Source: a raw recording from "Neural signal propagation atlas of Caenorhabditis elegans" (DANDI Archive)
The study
The authors activate single head neurons of immobilized, awake C. elegans one at a time with a cell-sized two-photon spot, usually about every 30 s, while imaging calcium across the head, to map how activity passes between neurons and compare this with the wiring.

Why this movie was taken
It is one excerpt of many recordings collected for that map, not chosen for its content; it may be uneventful. Worm 95, young adult, wild-type background (AML462), expresses nuclear GCaMP6s (brighter = more calcium) and the light-activated actuator GUR-3/PRDX-2 throughout its neurons. Left: fluorescence; small spots are neuronal nuclei. Right: dF/F against the first 7 s, orange up, blue down, saturating at ±100%, each frame averaged with the one before. Pulses: 7.5-8.0 s, aimed at ADAL (54% from left, 42% from top of each panel); 38.3-38.8 s, at an unidentified neuron (47%, 51%). A ring marks the aim from 3 s before, red during the pulse. 119 frames, 2 per second, 0 to 59.01 s. Each is a maximum projection of about 25 planes, so depth is lost. No motion or bleaching correction; movement gives paired orange and blue edges; a flash only during a pulse may be laser artefact. Scale not recorded; view may be rotated or mirrored.

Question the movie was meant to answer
Does calcium change at the targeted neuron or in other neurons after each pulse, and if so where, when and in which direction?

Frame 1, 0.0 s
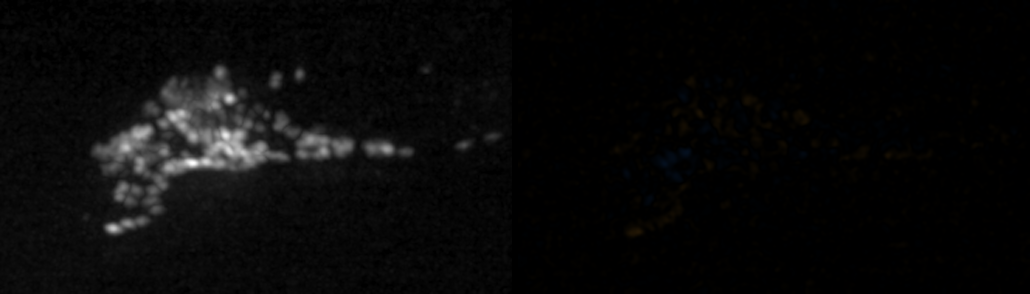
The worm's brain sits at rest here, before any stimulation. The bright spots are nuclei of head neurons, packed into ganglia around the nerve ring, where their processes meet. The string of nuclei trailing from the main mass is probably the retrovesicular ganglion and the start of the ventral cord, which would put the tail on that side.

Most C. elegans neurons signal with graded voltage changes. Depolarization opens voltage-gated calcium channels, and calcium drives release of transmitter and neuropeptides, while gap junctions pass current directly. Nuclear GCaMP6s reports this calcium with some delay and smoothing, and its resting brightness also depends on expression level. The two-photon pulse should activate GUR-3/PRDX-2 and depolarize ADAL, an interneuron of the lateral ganglion, showing whether its activity excites, inhibits or fails to reach other neurons.

At present, calcium is close to baseline almost everywhere, with only faint, mixed deviations. A small group of nuclei toward the presumed nose is slightly below its 7 s average, and the outlying row near it slightly above. These may be spontaneous activity, expected in an awake animal, or slight movement. No pulse has been given, so they set the background against which a response must stand out.

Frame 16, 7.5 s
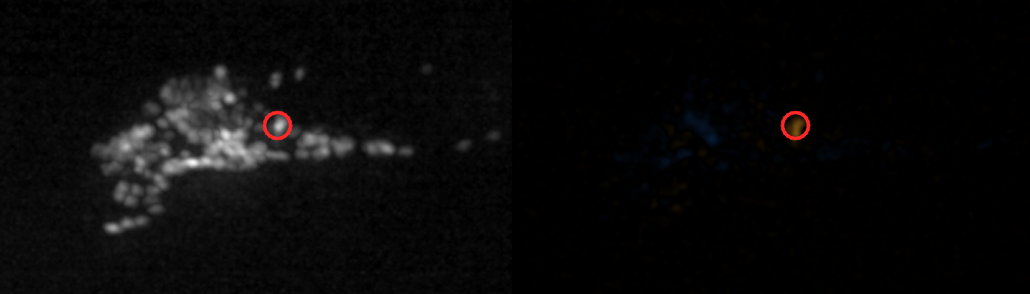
The light pulse has just reached ADAL, and its nucleus is the only one to brighten clearly, after staying at baseline through the last seconds before the pulse. If this is calcium, GUR-3/PRDX-2 is already depolarizing ADAL and opening its voltage-gated calcium channels. GUR-3 is a gustatory-receptor relative that, with the peroxiredoxin PRDX-2, makes cells sensitive to light and hydrogen peroxide. However, this first rise coincides with the laser, so some or all of it may be artefact; a calcium signal should outlast the pulse.

No other neuron shows a convincing response yet. An elongated group of nuclei nearer the nose is slightly dim, but it was above baseline at 1 s, below it at 4 s and nearly neutral at 5 to 6 s. It is therefore probably spontaneous activity or slight movement, not inhibition by ADAL. The weak deviations in the first frame also faded or reversed before the pulse, so they were fluctuations.

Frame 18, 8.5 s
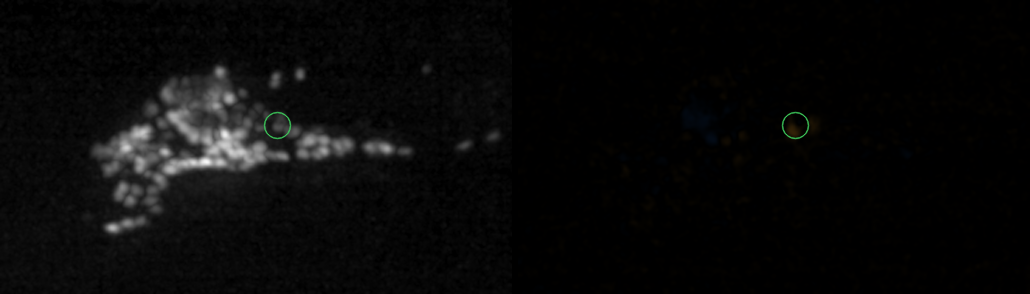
ADAL shows no sustained calcium response yet. Its nucleus was brightest as the pulse began, was already dimmer at 8.0 s and is back at baseline in the fluorescence half a second after the light ended. Nuclear GCaMP6s normally takes seconds to release calcium and dim, so a fall this fast suggests that most of the brightening was laser artefact. This weakens my earlier suggestion that it might show ADAL depolarizing. The faint dF/F excess left at ADAL is probably carry-over, since each dF/F frame is averaged with the one before.

This does not mean ADAL was not activated. How GUR-3 depolarizes a cell is not settled: signalling by its relative LITE-1 has been linked to G proteins and cGMP (PMC11563456), and LITE-1 has also been proposed to be a light-activated channel (PMC12135013). Either way calcium must build up and reach the nucleus, so a real rise could still emerge over the next seconds.

A small nucleus just tailward of ADAL is now raised by roughly a third, slightly more than its earlier fluctuations. It may be an early responder or a cell the light also reached, but one frame is too little to decide. The nuclei nearer the nose remain slightly dim, but less so than during the pulse, which argues against inhibition by ADAL.

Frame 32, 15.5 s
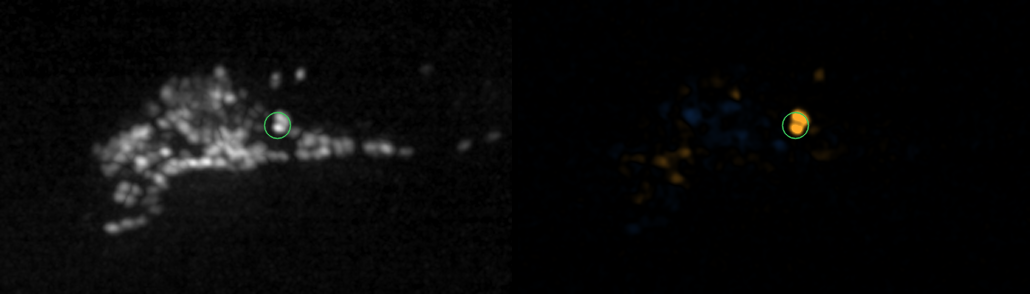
ADAL, or a cell right beside it, now shows a strong calcium rise that began roughly four to five seconds after the light ended. Two touching nuclei at the target start to lift at about 11.5 to 13 s, are clearly up by 14.5 s and saturate the dF/F scale by 15.5 s. No laser was on and no matching dim edge appears, so neither artefact nor movement explains this well.

The lower nucleus, nearest the aim, is probably ADAL, but its neighbour leads it by about a second. The lag could reflect slow GUR-3/PRDX-2 signalling that finally depolarizes the cell enough to open its calcium channels in bulk. The pair may rise together because light reached both, one drives the other, or they share an input. Spontaneous activity also remains possible from one trial.

Other neurons may already be joining. A small nucleus noseward of ADAL starts up at about 13.5 s, almost with ADAL, and is over 40% above baseline. The small nucleus just tailward of ADAL has stayed raised since the pulse. One ventral nucleus noseward stepped up by about 30% at 9 s and has held, but its surroundings fluctuate, so slight focus shift is possible there.

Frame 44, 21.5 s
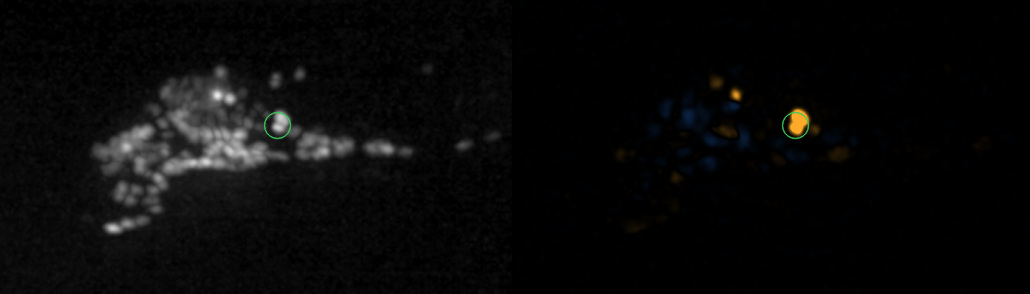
Calcium in the ADAL pair has climbed to its peak, more than 13 s after the light ended. Both nuclei are at the top of the dF/F scale, but the fluorescence, which is not saturated here, shows them still rising after 15.5 s: ADAL to about 3.7 times baseline and its neighbour to about 4.5 times. Such a slow climb fits prolonged depolarization, perhaps from persistent GUR-3/PRDX-2 signalling or the cells' own voltage-gated currents, with slow nuclear calcium clearance helping.

The small noseward neuron keeps rising, more than doubles its fluorescence by about 20 s and then holds. A constant dim edge beside it suggests slight movement, but does not explain the steady climb. ADAL could excite it through synapses, gap junctions or neuropeptides, but shared input or spontaneous activity remains possible.

A neighbouring dim nucleus also roughly doubles, peaks near 18.5 s and partly falls, so the two neurons do not simply share one signal. The nucleus just tailward of ADAL rises further too. From about 18 s a ventral nucleus tailward of ADAL, and more faintly several others, begin to lift. The diffuse dimming noseward is too weak to call inhibition.

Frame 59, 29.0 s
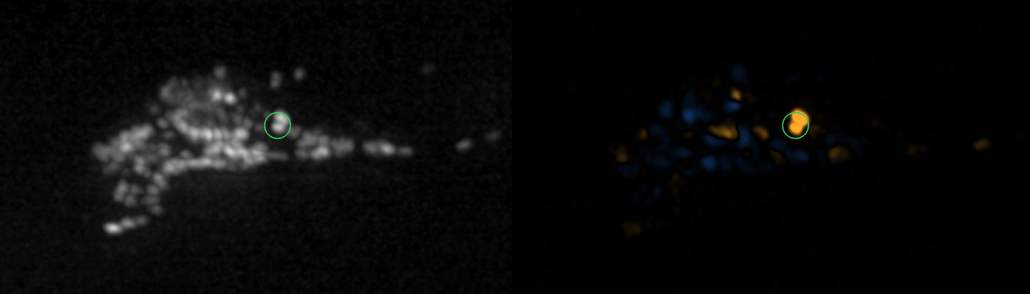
ADAL and its neighbour are just past their calcium peak at 29.0 s, about 21 s after the light ended. Their dF/F is still at the top of the scale, but their fluorescence has slipped: both have lost roughly a tenth to a sixth of their rise, and a notch now separates the nuclei. A fall this slow outlasts what nuclear clearance alone would usually explain, so calcium entry probably continued well after the pulse.

The small noseward neuron behaves differently: it fades gradually from about 23 s and has lost about 40% of its rise. Its neighbour has lost most of its own. If ADAL excited this neuron, the effect did not last as long as ADAL's calcium, perhaps through adaptation or synaptic depression; a spontaneous transient fits equally well.

A slower, wider rise is now under way. A row of nuclei noseward of ADAL, a nucleus between it and ADAL, a ventral nucleus tailward of ADAL and an isolated nucleus far tailward have climbed smoothly since about 18 to 22 s, to about 40 to 55% above baseline. The isolated nucleus has no matching dim edge, so calcium is likely there. Other nuclei dim over the same period, from antagonistic activity or a slight focus shift, so the extent of the spread is uncertain.

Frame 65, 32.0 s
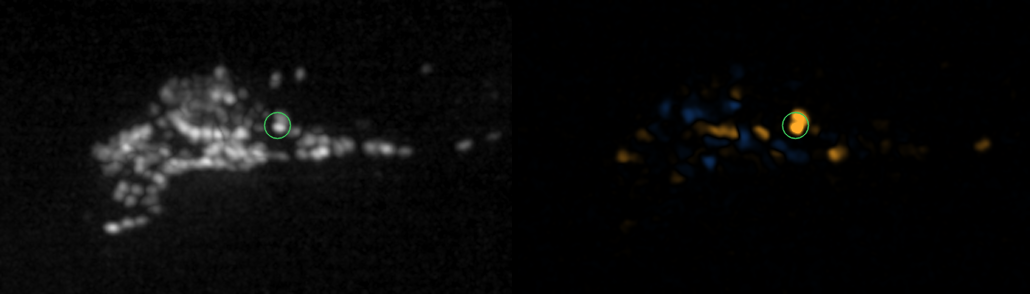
ADAL and its neighbour are beginning to separate in time. The upper nucleus, ADAL's neighbour, has lost over a quarter of its calcium rise and its share of the saturated dF/F area shrinks, while the lower one, probably ADAL, has lost only about a fifth. Calcium is therefore probably being cleared relative to entry somewhat faster in the neighbour, which suggests two cells with their own dynamics rather than one signal blurred across both. Slight focus drift could contribute.

The small noseward neuron continues its decline but is still about 50% above baseline, roughly 40% of its peak, so its transient is ending while ADAL's calcium is still high.

The slow rise elsewhere continues. The row noseward of ADAL, the nucleus between it and ADAL, and the two tailward nuclei are now about 55 to 80% above baseline, in step with one another although they lie far apart. A shared network state or slow peptide signalling would fit. A slight focus shift probably adds to the row, which has dim edges, but hardly explains the isolated tailward nucleus. They began to rise 10 s or more after the pulse, so they could equally be spontaneous, and they raise the background for the next stimulus.

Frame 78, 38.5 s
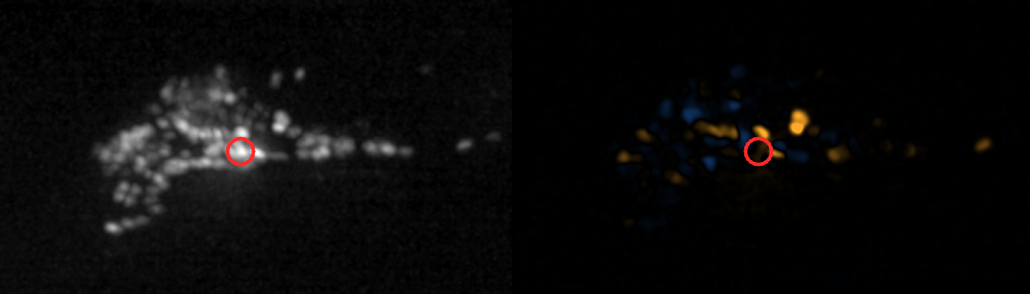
ADAL and its neighbour still hold raised calcium 30 s after their pulse, so the second stimulus arrives while the first response is only partly spent. The neighbour has fallen to about half of its peak rise and ADAL to about three quarters. Brief dips and recoveries in single frames, as around 35 to 37 s, are no larger than the frame-to-frame flicker, so the underlying course is a slow decline that is faster in the neighbour.

The unidentified target stays near baseline until its pulse. At 38.5 s it brightens in the fluorescence, but the glow spreads beyond the nuclei and target dF/F is only faintly raised, so this is probably mostly laser artefact. Two flanking nuclei are bright as well, but both had been climbing before the pulse, the tailward one most steeply from about 34 s; their rise cannot be a response to this light. If GUR-3/PRDX-2 acts as slowly here as it may have in ADAL, calcium could follow seconds later.

The noseward row and the far tailward nucleus are about 75 to 90% above baseline and levelling off. The small noseward neuron has almost returned to baseline. I see no new inhibition.

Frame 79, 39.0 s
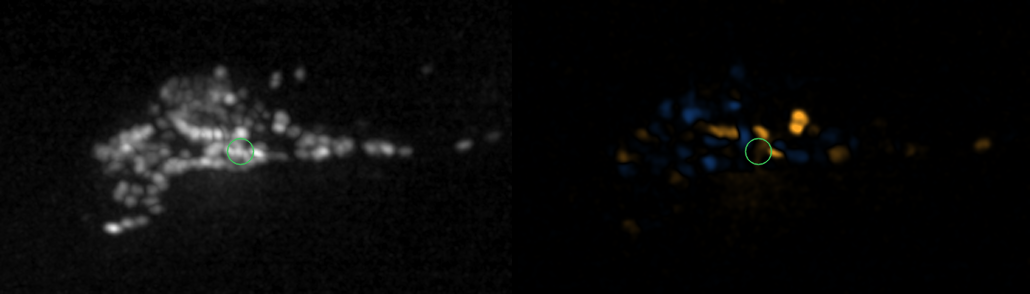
The unidentified target shows no clear calcium response that outlasts the light. Its brightening collapses within half a second of the pulse ending, and the surrounding glow goes with it, leaving several moderately bright nuclei at the aim point. Nuclear GCaMP6s cannot normally dim that fast, so this supports my reading of mostly laser artefact. The weak dF/F haze that remains extends into the area below the neurons, which points to carry-over from frame averaging rather than calcium. Only the tailward side of the aim point stays slightly above its level before the pulse; this may be the first calcium or the glow of the bright nucleus beside it.

The two flanking nuclei remain bright without the laser, so part of their signal is real fluorescence, but they were raised before the pulse and do not climb further. Neither can yet be called a follower of the target.

ADAL and its neighbour remain above the top of the dF/F scale, with no visible effect of the second pulse. A faint increase in the outlying noseward row is no larger than earlier fluctuations. ADAL's rise took four to five seconds to appear, so a slow response here is still possible.

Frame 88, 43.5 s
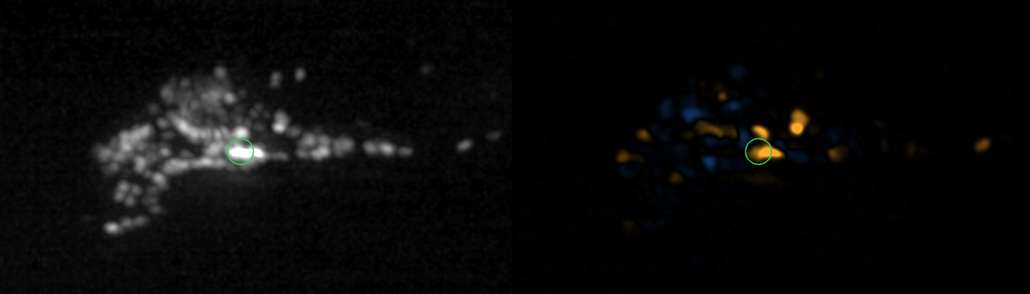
The second target now responds: calcium rises strongly in the aimed neuron, or one touching it. The tailward side of the aim point stays slightly raised after the pulse, the climb proper starts at about 41 s, roughly two seconds after the light ended, and by 43.5 s the aim point is the brightest spot in the fluorescence. With the laser off and no new dim edge, this is probably true calcium, and like ADAL's rise it is delayed, which strengthens the idea that GUR-3/PRDX-2 drives depolarization slowly.

The rise is strongest on the tailward side and merges with the flanking nucleus there. That cell was already rising before the pulse and gains more now, so it may be co-activated, coupled to the target, or only brightened by its glow. The other flanking nucleus changes little, and the faint haze below is probably out-of-focus glow.

ADAL's neighbour keeps declining, to about 40% of its peak rise, while ADAL keeps about two thirds, which supports separate dynamics. The neighbour's fall began long before the target's rise, so it is unlikely to be inhibition by it. The noseward row, which peaked near 39 to 40 s, also begins to fall.

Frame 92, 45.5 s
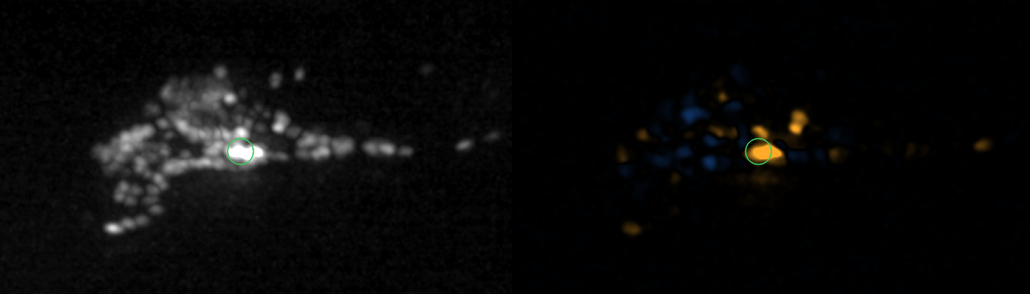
The second target is still gaining calcium, about seven seconds after its pulse. The saturated dF/F area, largest on the tailward side at 43.5 s, extends across the aim point by 45.5 s, and the fluorescence broadens with it. The aimed neuron itself is therefore probably filling with calcium, rather than only its tailward neighbour, although glow from one very bright nucleus could merge the two. The strengthening haze below fits that out-of-focus glow. Both views are saturated over the target, so its true size is hidden.

ADAL and its neighbour continue the slow decline that began before this pulse, the neighbour faster, with no change of pace as the target rises. Inhibition by the second target is therefore not needed to explain it.

One nucleus at the end of the outlying noseward row is raised by about a third. It flickers strongly from frame to frame, but its average has crept up since about 32 s, before the second pulse, so it is unlikely to be a follower of the target. The other flanking nucleus weakens slightly, which argues against it being driven by the target.

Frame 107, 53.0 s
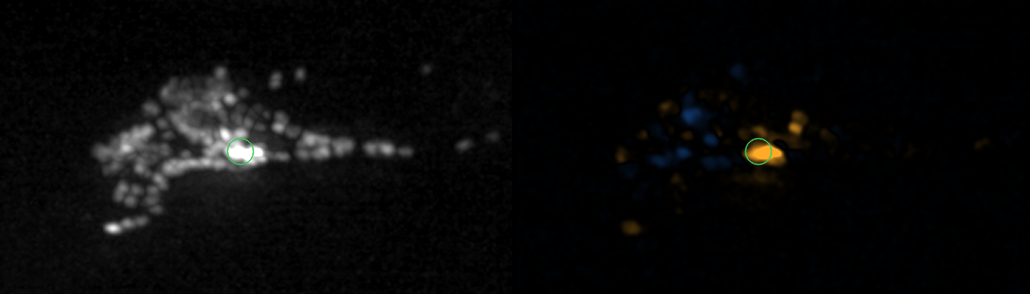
The second target keeps its calcium high while ADAL's long response winds down. The target and its tailward neighbour stay at or near the top of the dF/F scale through 53.0 s, almost 15 s after their pulse. The target is saturated in both views, so its course is hidden, but the out-of-focus glow around it was strongest near 47 s and has since eased slightly, so the peak may have passed. This long rise resembles ADAL's, so prolonged depolarization after brief GUR-3/PRDX-2 activation probably occurs here too.

ADAL's gradual decline continues, from about 190% above baseline at 47 s to about 150%, and its dF/F is no longer fully saturated by 53.0 s; its neighbour is down to about 60%. Calcium clearance exceeds entry in both, about 45 s after ADAL's pulse.

The slow rise elsewhere is ending. The far tailward nucleus, the ventral nucleus nearer ADAL and the noseward row have all fallen most of the way to baseline while the target stays high, so they do not simply follow the target. The nucleus at the end of the outlying row shows no new trend. Scattered dim nuclei noseward were already low before the rise, so they do not establish inhibition.

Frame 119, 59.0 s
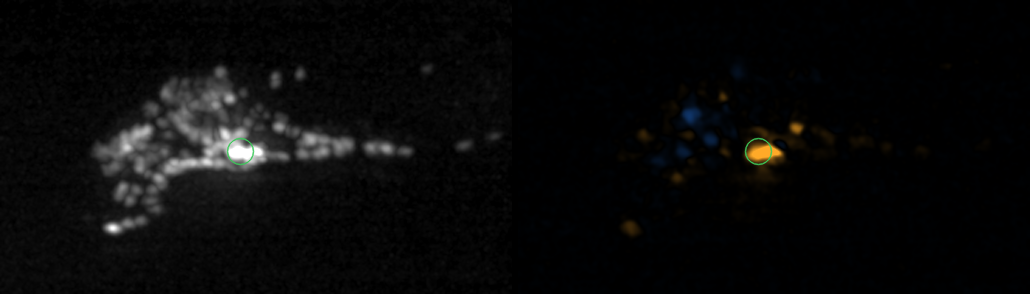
The second target still holds high calcium about 20 s after its pulse, so its response, like ADAL's, far outlasts the light. The tailward edge of the signal weakens and the saturated area in the fluorescence shrinks a little, while the aim point stays saturated. Calcium is therefore probably starting to fall, perhaps first in the tailward neighbour, although overlap prevents a clean separation.

ADAL and its neighbour now clearly part. The neighbour sinks almost to baseline by about 57 to 58 s, while ADAL remains about 130% above it and falls only slowly. This supports two cells with their own calcium entry and clearance.

The end nucleus of the outlying noseward row flickers around an almost unchanged average, which gives no support for it as a follower. The dim noseward nuclei change little, giving no new evidence of inhibition. Both pulses were thus followed by delayed, sustained rises at or beside their targets, but with one trial each, no downstream connection is established.

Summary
Neurons around the nerve ring signal largely through graded voltage changes, which open calcium channels; nuclear GCaMP6s reports this calcium with delay. Before the first pulse the network showed only weak fluctuations. ADAL's brightening during its pulse (7.5 to 8.0 s) vanished at once, so it was mostly laser artefact. From about 11.5 to 13 s, calcium rose in two touching nuclei, probably a neighbour first and then ADAL, peaked near 20 s at about four times baseline and then fell slowly, the neighbour almost to baseline by 58 s while ADAL stayed at about 2.3 times. A small noseward neuron rose from about 13.5 s, peaked at 20 to 22 s and had nearly faded by 40 s. A slower rise in scattered nuclei began at 18 to 22 s, peaked at about 34 to 41 s and mostly faded by the end. The second target repeated ADAL's pattern: artefact during its pulse (38.3 to 38.8 s), a short lag, a climb from about 41 s, then a high level to 59.0 s. Delayed, lasting depolarization through GUR-3/PRDX-2 probably explains both.

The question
Partly answered. Calcium increases at or beside both targets after their pulses: at ADAL from about four to five seconds after the light ended (half of the peak by about 15 s), and at the unidentified target from about two seconds after (saturated from about 43.5 s). In each case a touching nucleus rises too, so the source is not fully resolved. In four other worms of this dataset, five of eight targeted cells also rose about 4 to 7 s after the light, which makes chance spontaneous activity unlikely for the targets. For other neurons the movie gives no clear answer. The small noseward neuron is the best candidate follower of ADAL, although it starts within about a second of ADAL itself; none is convincing for the second target. No inhibition is established: one noseward group fell from the first seconds, before any pulse, to about half its brightness, and other dimming could be slight focus shift.

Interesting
1. Both responses start seconds after the light and outlast it by 20 s or more. This could mean slow GUR-3/PRDX-2 signalling or self-sustaining calcium currents. I am fairly sure of the timing, not the cause. Repeated pulses of varied length, an actuator-free control and voltage imaging would separate these.

2. ADAL's neighbour probably leads it by about a second, then declines faster. They may be co-illuminated, coupled or share an input, with different calcium clearance. I am fairly sure there are two cells, less sure which one was hit. Identifying them by NeuroPAL, targeting each alone and repeating in gap-junction (innexin) or *unc-13* mutants would test coupling.

3. A noseward row, a nucleus beside the second target and two tailward nuclei, one isolated, rise together over 15 to 20 s, well before the second pulse, then decline at their own rates. Other nuclei dim with the mirror-image course. This could be a shared network state or slow peptide signalling after ADAL's activation, or partly a slow focus shift; sideways movement is too small, and the isolated nucleus doubles with no dim edge. I am moderately sure some of it is calcium. Tracking nuclei in 3D against a calcium-insensitive red marker, with sham pulses and *unc-31* mutants, would test it.

